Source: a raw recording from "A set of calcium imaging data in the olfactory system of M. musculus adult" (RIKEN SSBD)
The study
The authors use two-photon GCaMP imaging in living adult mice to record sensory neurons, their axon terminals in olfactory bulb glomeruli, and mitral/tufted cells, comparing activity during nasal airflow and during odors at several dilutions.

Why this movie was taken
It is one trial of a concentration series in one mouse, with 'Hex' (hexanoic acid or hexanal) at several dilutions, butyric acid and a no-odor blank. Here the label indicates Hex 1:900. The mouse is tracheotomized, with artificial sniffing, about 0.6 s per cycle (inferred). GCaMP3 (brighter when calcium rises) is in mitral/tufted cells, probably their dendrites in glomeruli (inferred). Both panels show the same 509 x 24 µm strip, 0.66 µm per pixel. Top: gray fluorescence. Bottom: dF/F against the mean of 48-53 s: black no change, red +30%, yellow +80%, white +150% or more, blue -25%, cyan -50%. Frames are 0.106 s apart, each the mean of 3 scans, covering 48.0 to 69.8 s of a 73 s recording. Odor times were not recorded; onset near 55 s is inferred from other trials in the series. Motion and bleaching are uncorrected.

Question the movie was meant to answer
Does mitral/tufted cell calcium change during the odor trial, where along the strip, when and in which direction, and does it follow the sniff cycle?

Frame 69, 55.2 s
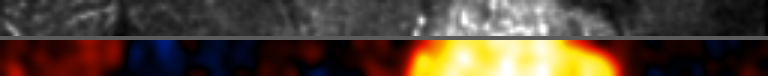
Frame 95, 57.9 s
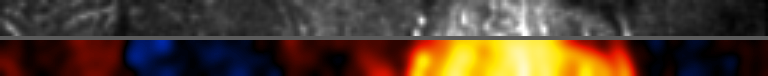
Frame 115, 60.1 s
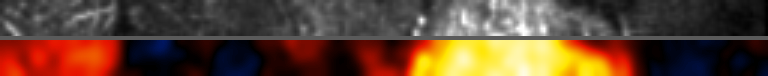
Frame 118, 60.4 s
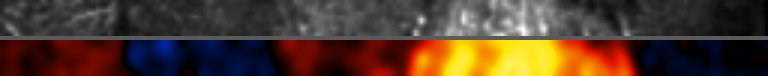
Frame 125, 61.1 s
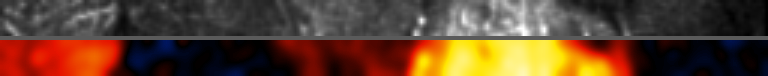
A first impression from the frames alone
One thin dendrite joins the odor response late and leaves it late. Seen: at 55.0-55.2 s the thin process does not stand out from the tufts around it. It separates from 55.4 s and is the brightest structure by about 56.0 s. When the tufts collapse from 61.2 s, it keeps about +40-50% until about 62.1 s, then fades in about 0.4 s. Notes treat mainly the late offset; the late onset makes it a delay at both ends. Simple slow clearance would smear the final fall, which is instead about as fast as the tufts'. Inference: this may be the apical dendrite of a different cell class, for example a mitral cell among tufted dendrites, driven through a polysynaptic or self-sustaining route and firing one or two sniffs past odor offset. Mitral cells are known from other work to respond later than tufted cells. The delayed offset is noted to recur in two other Hex trials.

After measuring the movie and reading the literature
One dendrite outlasts the odor response around it
In one mouse, one thin nerve-cell branch stayed bright about one second after its strongly responding neighbours had gone dark, in all three odor trials examined; it also stood out late at the start, but that can be explained by a slow build-up and not a late start.

Two things count against the first reader's account. First, its 'late at both ends' is only half right. Second, the tests its mechanism needs (a z-stack to the soma, spikes, synaptic block) cannot be run on these files.

The odor drives a broad band of mitral/tufted dendrites at 55.0 s, with a 0.60 s sniff rhythm, and the band falls to half at 61.5 s. One process about 4 um wide stays lit on a shoulder to about 62.2 s and falls to half at 62.57-62.66 s. This happens in 3 of 3 Hex trials. Fifty other columns per trial, treated identically, show nothing like it (at most 0.013, against 0.17-0.25). The delay holds for every flank weight and flank position tried.

At onset the process separates from its flanks only after about 55.3 s, as the reader saw. But its raw half-rise, 55.04-55.09 s, is close to that of the flanks. Fitting start, stop, speed and flank weight together puts its start at 54.95-55.08 s, with a slow rise of about 0.5 s; a start at 55.5 s fits clearly worse in all three trials. One trial allows up to about 55.3 s. So it joins slowly, and a late start is not shown.

Its stop is fitted at about 62.3 s against 61.4 s for the flank. Slow calcium with a saturating indicator reproduces the onset but misses the shoulder by 0.03-0.04. I favour a genuinely longer drive (65%), with slow saturating calcium not excluded (22%). The model with a free stop was chosen after seeing the data. Offset does not move over a labelled 27-fold dilution range, but the flank amplitude hardly moves either, so this is weak evidence against lingering odor.

Could processing have made it? Each frame averages 3 scans (0.106 s), far shorter than a 0.85-1.1 s delay, and smoothing would spread a signal in space, not prolong it. Gamma was undone. The 1:8100 trial is practically unclipped. The excerpt contains both edges. Row-averaging did not create it, since all row bands show it. The onset result does depend on background subtraction.

Nearest known work opened: PMC6597857, where sister cells on one glomerulus differ in rise and duration, some mitral responses outlast sensory input, and onset latency did not separate mitral from superficial tufted cells. PMC5890244 shows similar sister diversity. What is left as new is a single process outlasting co-active tufts by about a second, in 3 of 3 trials, in one mouse. It is a modest new case of a known kind; the cause is untested and the source paper was not reached.

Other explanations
1. Same drive, slow calcium clearance plus indicator saturation (about 22%). For: slower tau; amplitude-dependent plateau possible; a two-stage saturating filter leaves almost no onset error (0.000-0.006). Against: it misses the shoulder by 0.030, 0.038, 0.043 and needs a Hill exponent at its limit of 4 in two trials. Adding a delay misses by 0.031-0.044. The offset is not earlier in Hex8100, where the process amplitude is about 30% lower. Calcium and indicator level cannot be measured here, so it is not excluded.
2. Late at both ends, a delayed copy (about 10%). For: the subtracted onset of about 55.5 s. Against: joint fits prefer a start with the tufts and delay+slow+saturation misses the shoulder.
3. Release from inhibition when the tufts stop (about 5% as sole cause). For: residual rises at 61.4-62.1 s at high flank weights. Against: flat at about 0.66 or less.
4. Lingering odor read by a more sensitive cell (about 5%). Against: offset 62.57, 62.66, 62.63 s over a 27-fold range of labelled dilution. Weak test: flank amplitude also hardly changes (0.434, 0.406, 0.411), so input may be saturated and delivered dose is unmeasured.
5. Motion, focus, clipping, averaging or display (under 2%): see the full report.
Process from another glomerulus or a non-mitral/tufted cell: compatible with the observation and not testable.

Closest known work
NEAREST: PMC6597857 (opened). Same: artificial inhalation and two-photon calcium imaging; sister tufted cells of one glomerulus differ in rise time and duration; some mitral responses outlast sensory input, with intrinsic properties or external-tufted drive proposed. Mitral and superficial tufted cells did not differ in onset latency, though half-width durations did. Differs: somata, single inhalations at 0.25 Hz. Left as new: one process among co-active tufts shown to outlast them by about 1 s after a many-sniff odor, in 3 of 3 dilutions.
PMC5890244 (opened): sister M72 cells have diverse responses, not related to recording depth. Differs: spikes, first sniff, awake.
PMC8059884 (opened): glutamate onto tufts shows slow rises (hexanoic acid an example) and prolonged returns after offset. Differs: whole glomeruli.
PMC3578271 (opened): juxtaglomerular ON, OFF and inhibited cells; its OFF cells begin at offset, this process is on throughout.
PMC13066794 (opened): persistent OFF responses in mitral/tufted glomerular dendrites, largely separate from ON.
PMC10957668 (opened): review; mitral and tufted cells fire at different respiratory phases.

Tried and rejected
Late start at onset, which my first draft accepted: dropped after joint fits. Antiphase sniff lag: depends on flank weight. Extra-sniff bump at 62.07 s: step about 0.01, near frame noise. Clipping. Slow filter, delay plus slow, two-stage filter, without saturation: each misses the shoulder by about 0.09. Dose shift: none, but a weak test. Another dilution (Mouse2_10) could not be opened. Other late structures: within the driven territory only x=519-528 stays above 0.08 in the main movie; elsewhere x=315-318 is just at that level.

